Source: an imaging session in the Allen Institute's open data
# The interneurons that come on when the mouse holds still

Most inhibitory neurons in this patch of visual cortex did the expected thing: they came on when the mouse ran. About one in eight followed another rule. During a visual task, this mostly shallow group was most active when the mouse stopped moving altogether, and it was turned down when the mouse licked for water. A second group, at middle depths, mirrored it. The two were opposed through the whole hour of the task. When a film was played, the opposition faded and both groups preferred running.

The task's motionless moments had a further oddity. The inhibitory population was then at its quietest, and it responded least to a repeated picture. Yet it still signalled which picture was on the screen, and that was when the mouse most often reported that the picture had changed.

## The circuit and the experiment

Inhibition in the cortex comes from several families of cells. Broadly, parvalbumin (PV) cells inhibit the bodies of excitatory neurons, somatostatin (SST) cells inhibit their dendrites, and VIP cells inhibit other interneurons, especially SST cells, which inhibit them in return. Layer 1 holds further types, including neurogliaform cells. The families are often studied one at a time. In this male mouse, four and a half months old, the calcium indicator jGCaMP8s was targeted to all inhibitory neurons, so their relations could be watched directly. The price is that no cell's family is known, and every assignment below is a guess.

Eight planes in primary visual cortex, each 400 µm wide and lying 36 to 296 µm deep, were imaged almost 11 times a second. They gave 287 usable cell bodies. Activity is given as the percentage rise in fluorescence above a cell's baseline (ΔF/F).

The mouse was at a late stage of training in change detection. One of eight natural images flashed for 250 ms every 750 ms, and a lick just after the image changed earned water. No flashes were omitted. Five minutes of grey screen came before and after the hour-long task, followed by ten showings of a 30-second film.

The mouse performed modestly, catching 61 of 272 changes, and it alternated between spells of running and spells of licking. The wheel reveals three states. The mouse was running before 37% of flashes. Before 39% it was fidgeting, rocking the wheel without going anywhere. Before 16% it was motionless, in pauses that typically lasted a second or two and at most 22 seconds. The remainder fell between these states.

## 1. Running recruits most of the inhibitory population

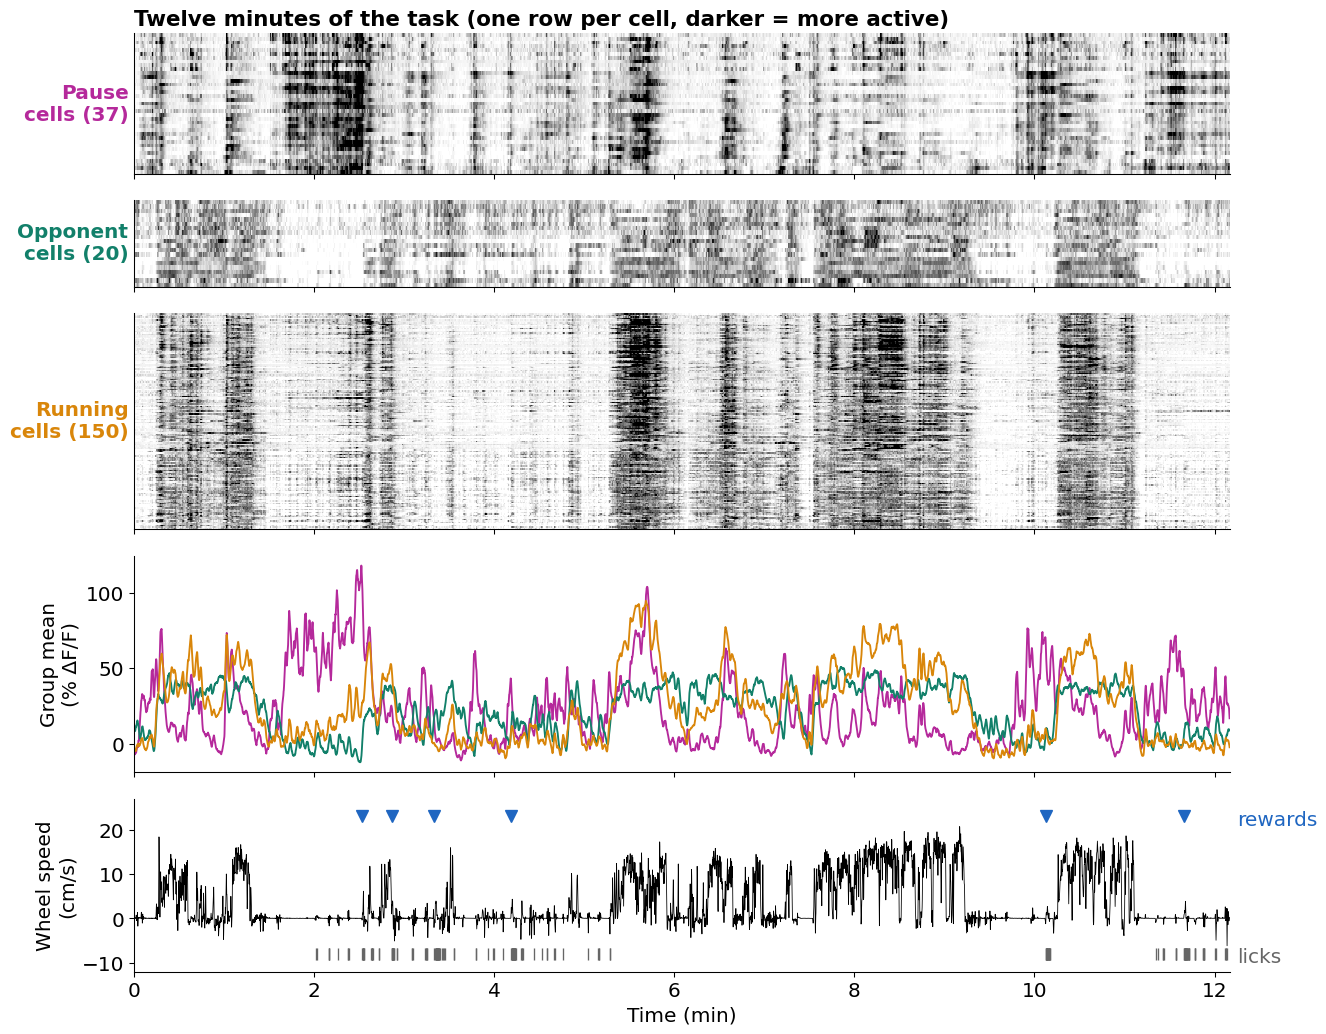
The broad dark bands in the largest group of cells coincide with bouts of running. During the task, running raised the activity of 240 cells (84%) and lowered that of 21 (7%). Mean activity was 36% during running, 15% during fidgeting and 10% when the mouse was motionless. Recruitment was nearly complete at 184 and 234 µm, where 79 of 80 cells joined in, and about 70% in the shallowest plane and the two deepest.

One shared pattern, which followed running, accounted for 36% of the variance in the cells' activity. The 150 cells that followed it closely, and belong to neither group described next, are called running cells here. They kept their preference on the grey screen after the task (57% running, 22% stationary). They did not show it on the opening grey screen (18% and 23%), although the only long run there came in the first minutes, while fluorescence was still settling.

This is the standard result. Running is known to excite VIP, SST and PV cells alike during visual stimulation (Pakan et al., 2016, eLife). Neuromodulators and stronger drive from excitatory cells are the likely causes.

## 2. Two intermingled groups rise and fall in opposition

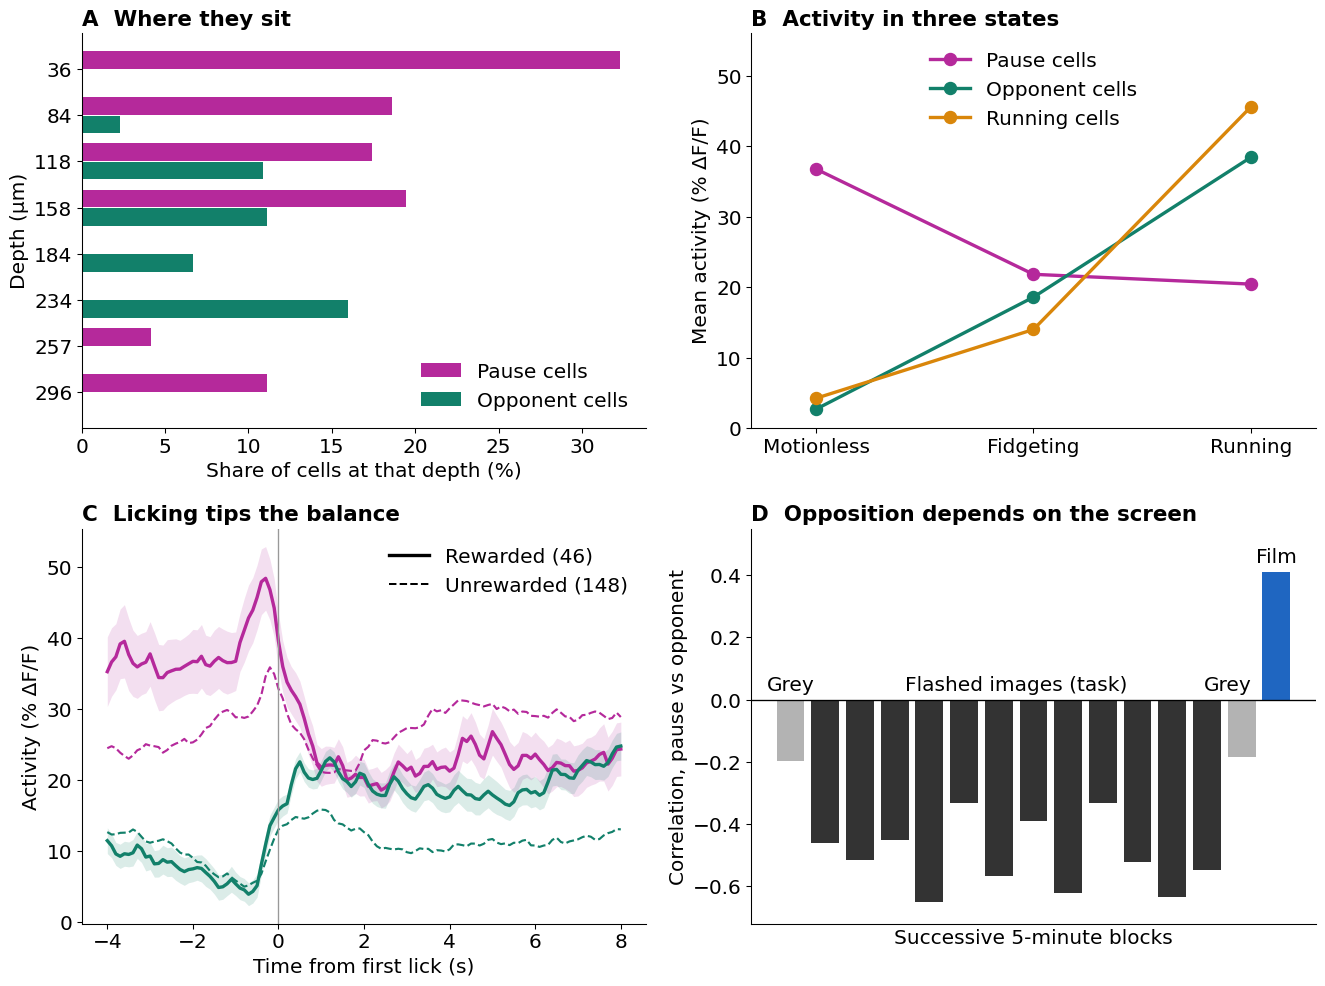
A second pattern accounted for 13% of the variance, and no other reached 4%. At one end of it lay 37 cells, called pause cells here. At the other lay 20 opponent cells. They are the two ends of a continuum, without sharp borders, and about a fifth of the pause cells were in fact most active during running.

Pause cells were shallow (panel A). Thirty-three sat at 158 µm or above, and they made up a third of the cells in the top plane, in layer 1. Nineteen of the 20 opponent cells sat between 118 and 234 µm. Across the cortical surface the groups were mixed together. The 11 most typical pause cells, all between 84 and 158 µm, behaved almost as one unit, with an average pairwise correlation of 0.75 although they lay up to 390 µm apart.

Very small movements mattered to these cells (panel B). Pause cells averaged 37% when the mouse was motionless, 22% when it fidgeted and 20% when it ran. Opponent cells averaged 3%, 19% and 38%. For pause cells, then, fidgeting was about as effective as running, and a simple split into running and resting would hide much of their behaviour.

The two groups' activity correlated at −0.52, where unrelated timing would give values within about ±0.12. Groups picked from one half of the task were just as opposed in the other half (−0.50 and −0.59). The opposition held within each of the three states, and it remained at −0.56 once wheel movement and licking were accounted for.

Pause cells were not simple detectors of stillness. Measured movement explained 63% of the variance in the opponent group but only 13% in the pause group. Pause cells produced 73 large collective surges, typically about 6 seconds long, which reached a median of 77% from a usual level of 18%. Twenty-six of these surges peaked during running.

The strength of the opposition is less certain than its sign. Before correction for light from the surrounding neuropil, which both groups share, the correlation was only −0.16, or −0.26 outside running. Even in that uncorrected light, however, the step from fidgeting to motionless brightened pause cells by about 6% and dimmed opponent cells by 9%, while the neuropil changed by less than 2%.

Mutual inhibition between a shallow VIP or layer 1 population and SST cells would produce this see-saw. So would a common input acting on the two with opposite signs, and neither group consistently led the other. Most VIP cells prefer running, which argues against the simplest assignment. But work that identified imaged cells by their genes found exceptions among shallow cells: a Reelin-expressing VIP type and one neurogliaform subtype were more active at rest (Bugeon et al., 2022, Nature). These are reasonable candidates for the pause cells.

## 3. Collecting a reward tips the balance

When a stationary mouse caught a change and drank, pause cells rose briefly, and then the see-saw swung within about a second (panel C above). Over 46 such rewards, pause cells fell by 16 percentage points from a starting level of 37%, and opponent cells rose by 13 points. The fall was significant in 34 of the 37 pause cells and the rise in all 20 opponent cells. The new balance lasted at least 8 seconds. This was more than the decay of a high starting level, since equally active pause cells lost only 1 point when no lick followed.

Unrewarded licks began the same swing, but it soon faded. Over the same window, one to four seconds after the first lick, pause cells were down 2 points and opponent cells up 4. Opponent cells started to rise about half a second before the tongue reached the spout, whether or not water came. The mouse began to rock the wheel at about the same moment, and movement alone could explain their rise. On 21 occasions when it started moving without licking, opponent cells rose by 17 points, although pause cells did not fall.

The trigger is therefore probably the action, or the arousal that goes with it. Water may merely prolong it, as rewarded bouts held a median of 14 licks against 3, along with about twice the wheel movement. The direction is notable, because reward excites most VIP cells across the cortex (Szadai et al., 2022, eLife). If pause cells are VIP cells, they are an unusual kind.

## 4. During a film, the opposition fades and pause cells prefer running

The two groups were opposed in all twelve five-minute blocks of the task, with correlations from −0.33 to −0.65 (panel D above). On the grey screens the correlation weakened to about −0.2. During the film it was +0.41, because both groups now rose with movement. Pause cells averaged 101% while the mouse ran and 67% while it was motionless, and 34 of the 37 preferred running, though most of that running came in one long bout. With movement accounted for, the correlation was −0.07. Stricter removal of neuropil light left it at −0.4, against −0.6 in the task, so the opposition may have weakened without vanishing.

The film doubled the activity of the whole population, and it drove pause cells harder than anything else did. They averaged 86%, against 24% in the task and 39% on the grey screen just before, and all 37 had their highest mean activity during the film. Opponent cells preferred the flashed images, averaging 24% in the task and 14% during both the film and the preceding grey screen. They still tracked the film, as did nearly the whole population: 283 of 287 cells repeated their time course across showings.

A preference for stillness is thus not a fixed property of pause cells. One guess is that repeated flashes give opponent cells enough drive to compete, whereas the film excites pause cells so strongly that shared input swamps the competition. There are precedents. VIP and SST cells have complementary contrast preferences (Millman et al., 2020, eLife), and in this task VIP cells are suppressed by familiar images but driven by novel ones (Garrett et al., 2020, eLife). The film came only once, last and without rewards, so its content cannot be separated from time or motivation.

## 5. Stillness removes the early response to a repeat, but a change still gets through

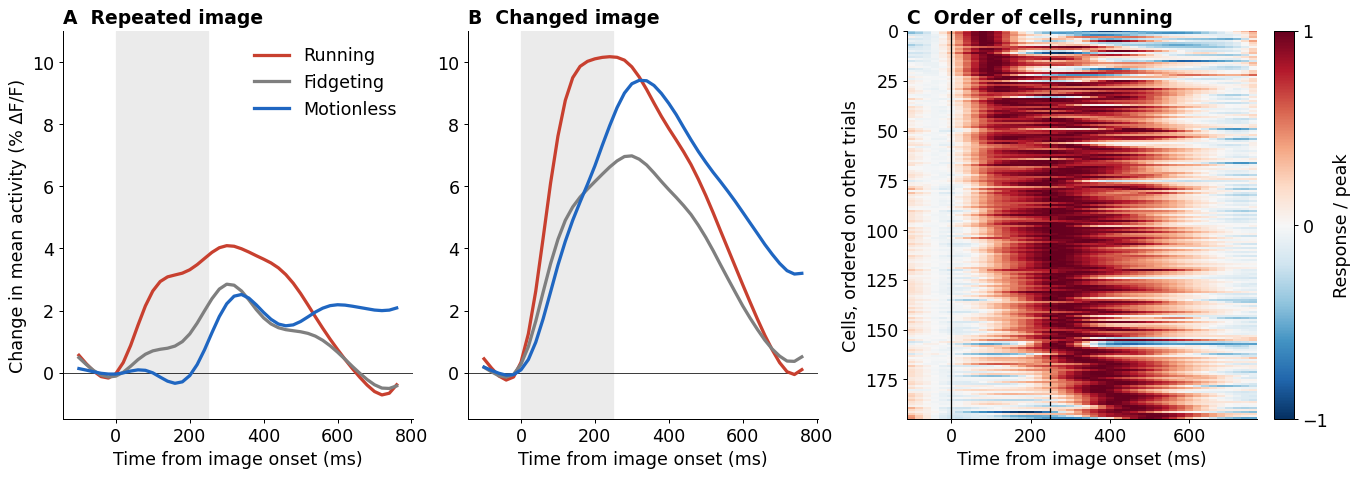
In the running mouse, a repeated image raised population activity within about 60 ms (panel A, where shading marks the image). The early response, the rise from just before the flash to 90 to 170 ms after onset, averaged 2.9%. It shrank to under 1% during fidgeting and was −0.1% when the mouse was motionless. Given equal numbers of flashes, 169 cells were excited early during running and only 44 when the mouse was motionless, when at least as many were suppressed. What remained was a late wave, which started shortly before the image disappeared and peaked near 320 ms.

A changed image got through in every state (panel B). Its early response was 8.9% during running, 5.5% during fidgeting and 4.8% in the motionless mouse. The mouse's eyes were evidently not just shut. Depending on state, 132 to 210 cells responded more to a change than to a repeat, and at most two did the reverse. The enhancement was largely spent after one flash: on the first repeat, the response was down to 2.6% during running and near zero when motionless. Stricter removal of neuropil light roughly halved these amplitudes but kept the pattern.

A change thus added a fairly constant 5 to 6 points, on top of a response to repeats that depended on state. The likely mechanism is image-specific adaptation in the excitatory input. Running may lift the weakened, adapted input back above the interneurons' threshold, while an unadapted input is strong enough in any state. No prediction of the change is needed.

During running, the cells responded in a stable order (panel C; rank correlation 0.86 between separate sets of trials). Of 195 cells with a reliable response, 94 reached half their peak by 100 ms, 69 did so later in the flash, and 32 only after it had ended. Fast and slow cells were mixed within planes, and activity began almost together at all depths: the first wave reached half its height at about 40 to 70 ms in every plane. Slow cells were dominated by a larger, later wave. The first wave would fit feedforward drive, and the later one local recurrent drive or a response to the image going off.

Responses were broad. Among the 243 cells excited by any image, the typical cell answered five of the eight. Another 37 cells were only ever suppressed.

## 6. In the motionless mouse, cells fluctuate together but still identify the image

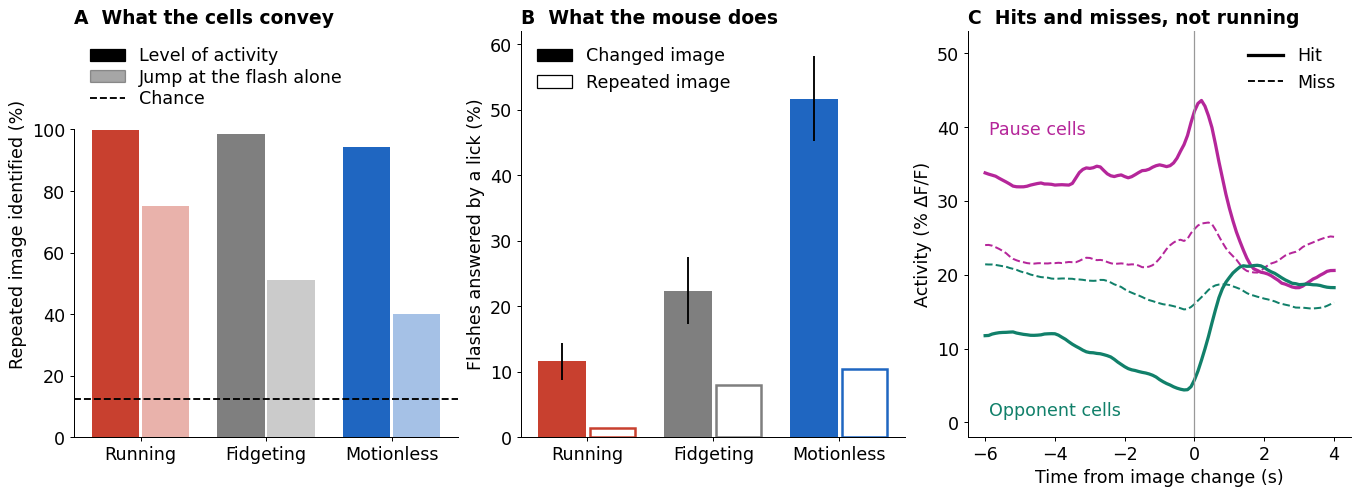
The level of activity across the cells after a single repeated flash identified the image, on held-out trials, almost every time during running. It did so 98% of the time during fidgeting and 94% when the mouse was motionless, against a chance level of 12.5% (panel A). Much of this pattern lasted through the grey gap between flashes, helped by the slow decay of calcium signals.

Stillness did weaken the fresh jump in activity at each repeat. That jump alone identified the image 75% of the time during running, 51% during fidgeting and 40% when motionless. The large population made up for weaker individual signals, as the activity levels of just 30 cells scored 77% during running and 56% when motionless. The jump at a changed image stayed informative, scoring 95% and 84%.

As the signal weakened, shared noise grew. The flash-to-flash correlation of the jumps between pairs of cells was 0.05 during running, 0.08 during fidgeting and 0.10 when motionless. It hardly depended on distance, being 0.104 for cells within 75 µm of each other and 0.097 for cells more than 250 µm apart. Fluctuations at 1 to 5 Hz that were common to different depths had about three times the power they had during running. Movement of the brain is a poor explanation, because they were largest when the animal moved least.

This resembles the synchronised state of quiet wakefulness, in which waves of input sweep the whole local network. The average response in the motionless mouse even appeared to ring, with a faint crest near 80 ms and others near 320 and 580 ms. Familiar stimuli are known to evoke oscillations near 5 Hz in mouse visual cortex (Gao et al., 2021, Journal of Neuroscience). Here, though, the second crest could partly be a response to the image going off, and the ongoing fluctuations had no stable peak frequency. A true rhythm is not established.

## 7. The mouse reports changes most often when it holds still

Behaviour did not follow the strength of the visual response (panel B above). The mouse caught 12% of changes while running (15 of 129), 22% while fidgeting (15 of 67) and 52% when motionless (31 of 60). The advantage of being motionless over fidgeting appeared in each third of the session. It survived allowance for the image shown and the time since the last lick. It was more than eagerness, because false licks to repeated images were similar in those two states, at 10% and 8%. The running mouse, by contrast, hardly licked at all, with 1.4% false licks, so its low score largely reflects a reluctance to respond.

The misses do not look like failures of this circuit to register the change. From the cells' early responses, a change could be ranked above a repeat 90% to 95% of the time in every state, and just as well when only missed changes were counted. In the stationary mouse, the early response was no larger on hits than on misses (4.4% and 5.2%). Even the running mouse reacted to changes it did not report, slowing briefly by 2.2 cm/s against 0.6 cm/s after a repeat.

What did differ was the balance beforehand (panel C above). For seconds before a hit, pause cells were high and opponent cells low. When the balance in a stationary mouse leaned furthest towards pause cells, it caught 23 of 42 changes. At the other extreme it caught 9 of 43. This does not show that the cells influence the decision. Once small wheel movements were taken into account, the balance added no reliable prediction of its own. It is best read as a cortical sign of a waiting state that is also visible in the body.

## What this suggests about the circuit

In this one session, inhibitory activity in upper visual cortex varied along two main axes. One set the overall amount and followed running. The other shifted activity between a shallow and a somewhat deeper set of interneurons, and it was sensitive to tiny movements, to drinking and probably to the kind of stimulus on the screen.

If those sets have different targets, as their depths hint, then a pause may move inhibition from one part of the circuit to another as well as reducing it. A further guess is that the quiet state suits this task, since repeats evoke almost no net early response and a change stands out. Against that guess, changes were at least as easy to read from the cells during running, so the states more likely differ in whether the mouse acts on the signal. Excitatory cells, pupil size and facial movements were not measured here. The most useful next fact would be the molecular identity of the pause cells.

